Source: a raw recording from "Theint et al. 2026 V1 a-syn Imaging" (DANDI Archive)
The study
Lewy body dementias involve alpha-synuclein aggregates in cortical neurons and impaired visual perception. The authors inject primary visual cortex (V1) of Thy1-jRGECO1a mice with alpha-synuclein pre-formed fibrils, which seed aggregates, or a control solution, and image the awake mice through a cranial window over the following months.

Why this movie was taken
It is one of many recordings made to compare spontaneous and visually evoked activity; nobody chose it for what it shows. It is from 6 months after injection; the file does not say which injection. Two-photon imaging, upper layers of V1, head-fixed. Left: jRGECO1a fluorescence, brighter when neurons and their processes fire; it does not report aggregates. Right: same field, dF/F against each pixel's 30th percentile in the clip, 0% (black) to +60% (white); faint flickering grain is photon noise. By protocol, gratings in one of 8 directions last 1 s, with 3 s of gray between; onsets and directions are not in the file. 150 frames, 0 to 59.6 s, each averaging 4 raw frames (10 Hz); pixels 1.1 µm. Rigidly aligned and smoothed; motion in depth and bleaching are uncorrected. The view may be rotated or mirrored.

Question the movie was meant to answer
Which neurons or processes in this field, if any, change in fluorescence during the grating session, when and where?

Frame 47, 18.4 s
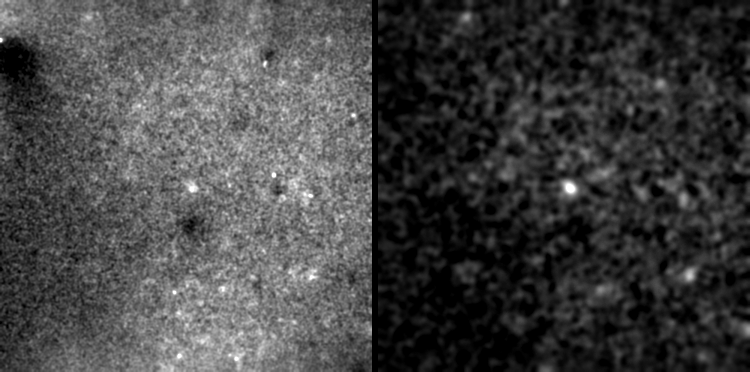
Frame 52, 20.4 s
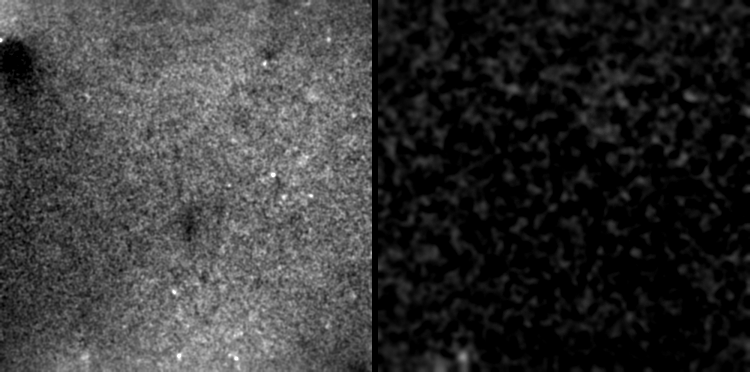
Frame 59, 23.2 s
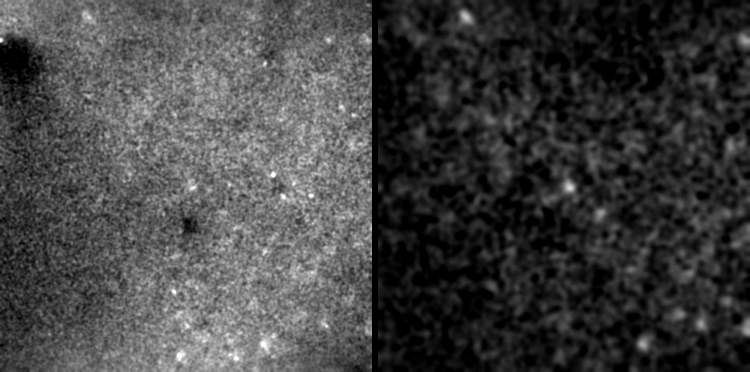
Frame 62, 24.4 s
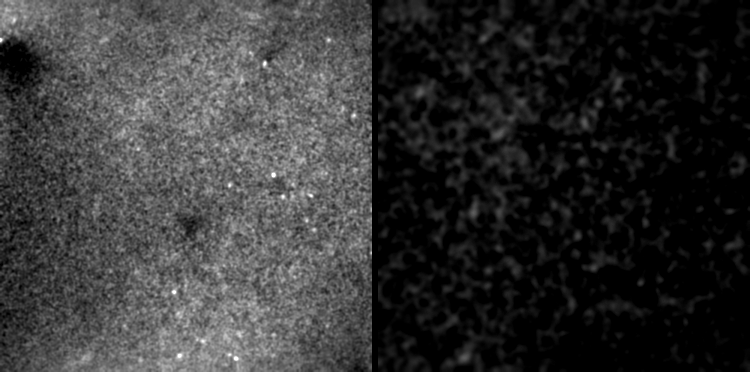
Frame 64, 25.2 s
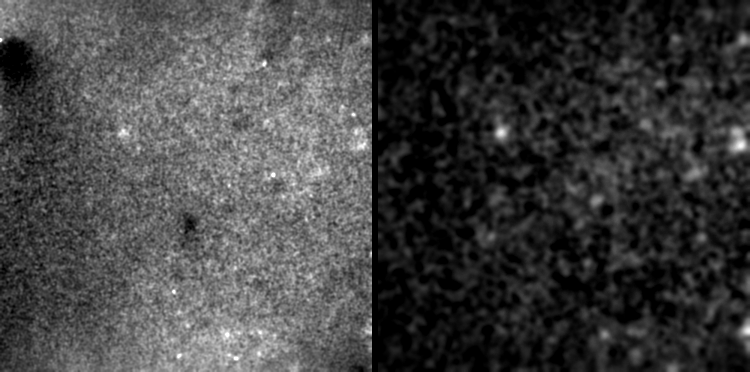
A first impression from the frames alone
The strongest gray-period burster goes quiet when the next grating is due, in all three of its clear bursts. Seen: this one spot (within about 1 µm) bursts at 18.4-19.6 s, 23.2-23.6 s and 42.0-43.6 s. The bursts start 2.0-3.2 s after an inferred onset. Each collapses in the sample at the next onset: 42 to 16% at 20.0 s, 37 to 8% at 24.0 s, and from above 50% to 21% at 44.0 s. The bursts differ in length (about 0.8 to 2 s) but share an end time, so the ending looks better tied to the stimulus than the start. The three bursts follow positions 5, 6 and 3 of an assumed eight-step order, so an off-response to one preferred direction is unlikely. Inference: the neuron may be active under gray and suppressed by gratings. An additive light flash would not by itself shrink the difference from the surroundings this much. Three events, and a weak one at 26.0-26.8 s that ended earlier, leave chance open.

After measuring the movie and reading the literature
Active spots fall silent together every 4 s
The bright spot's 3 bursts do end at a light pulse that probably marks grating onset, but this is not special to it: in 31 of 33 cases another spot that was active just before the pulse lost more than half its signal within 0.4 s.

What the claim most needs, alignment to logged grating onsets, cannot be run: the file has no onsets or directions. The clock comes from stray light. The darkest pixels peak every 4.0 s, in 15 of 15 cycles.

On that clock the first reader's observation holds. The spot's 3 bursts start at different phases and 3 of 3 end at the pulse, falling to 0-30% of the previous frame. It ranks 4th of 91 sites, and its 8-9 px profile does not show that it is a process.

The ending is not its own property. With it and one driven site removed, 33 site-onset pairs (23 sites, 13 onsets) were active just before the pulse; 31 fell below half within one frame, and 5 stayed above threshold. On average 16% of the signal survives, against 53% at other phases. Activity stays low for about 1.2 s and returns for 2.8 s, close to 1 s of grating and 3 s of gray. Of 89 sites, 68 were active only in the later phases, where shuffling gives 32-49. A driven site is bright in the quiet phases, so ON responses can be seen.

Could handling of the data produce this? Averaging four raw frames and smoothing blur timing to 0.4 s, and a one-minute excerpt limits the count. But transients injected into the decoded movie and passed through my display conversion and analysis keep 57% across the pulse, as at other phases, and shifts are about 0.1 px. Raw-stage alignment and averaging were not simulated.

Measurements against a simple onset account: the drop comes at the light here, one frame later in the same mouse at 4 months, where the light clock is weak, and 1.2 s later in mouse 458. Mouse 933 has too few pairs to tell. Activity here already sags in the frame before the pulse, and some sites start at it. Neither of two black-screen movies shows the drop. A drop locked to the stimulus cycle is therefore well supported; that it is suppression at onset is the best reading, at about 0.6. If the pulse were grating offset, the late bursts would be responses instead.

The cause is untested: inhibition, lost drive and arousal all fit. The nearest paper opened reports grating suppression as common in VIP cells and rare in other lines. What remains new is many sites of a mainly excitatory line stopping together, in one field for one minute. The source paper could not be opened and the injection is unknown, so nothing here bears on alpha-synuclein.

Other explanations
1) The pulse marks grating OFFSET or another screen event, and late-cycle bursts are visual responses that end with it: 0.25. For: pulse shorter than 1 s; raw frame ~240 fits either edge if stimuli began with imaging; in mouse 458 the drop follows the light. Against: the 1.2/2.8 s split and the driven site. 2) Delayed rebound after the grating plus ordinary decay, without suppression: 0.07. Late reactivation is known and may explain burst starts, not 0.16 against 0.53. 3) Light, motion, focus or processing artefact: 0.03. Injected transients survive the pulse (0.57), shifts ~0.1 px, static contrast 0.997 at phase 0 (though 0.961-0.968 at phases 3-4), saturation no higher at phase 0. 4) Arousal or startle at the screen change: about 0.05 alone; no pupil or running data. 5) Chance in this one site: not needed, but selection explains why it looked special. 6) Direction-tuned off-response of this site: unlikely; no recurrence 8 trials later (z 11.2 then 1.4), though population correlation is highest at lag 8. 7) A suppressed-by-contrast cell: not excluded.

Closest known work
Nearest: PMC7591255 (opened at passages). High-contrast gratings of all directions suppress a substantial fraction of VIP cells in mouse V1, rarely cells of other Cre lines; it cites 1-5% suppressed-by-contrast neurons. Same: activity below the blank-screen level during gratings. Left as new: many sites of a Thy1 field stopping together within 0.4 s, without cell types or logged onsets. PMC3661981 (opened at passages): large stimuli suppress responses of most V1 neurons; about response size, not interrupted ongoing bursts. PMC4537103 (opened at passages): a flashed grating evokes a late reactivation of ~2 s in awake mouse V1; like the late bursts, not their abrupt end. PMC6181368 (opened at passages): Thy1-jRGECO1a half-decay 110-180 ms. PMC8643497 (opened at passages): alpha-synuclein seeding raises activity in somatosensory cortex; no grating suppression.

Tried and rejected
Light, motion, focus, saturation and processing artefacts. Ordinary decay as the whole account. A site-specific effect (site removed, effect stayed). One driven site (removed, stayed). Thresholds 3-6, both clip halves, both field halves (same direction). Session-fixed pulse time: its raw-frame phase differs between movies, so onset cannot be read from frame numbers. My first draft called mouse 933 a negative; a check shows it is underpowered. 32 calls used.

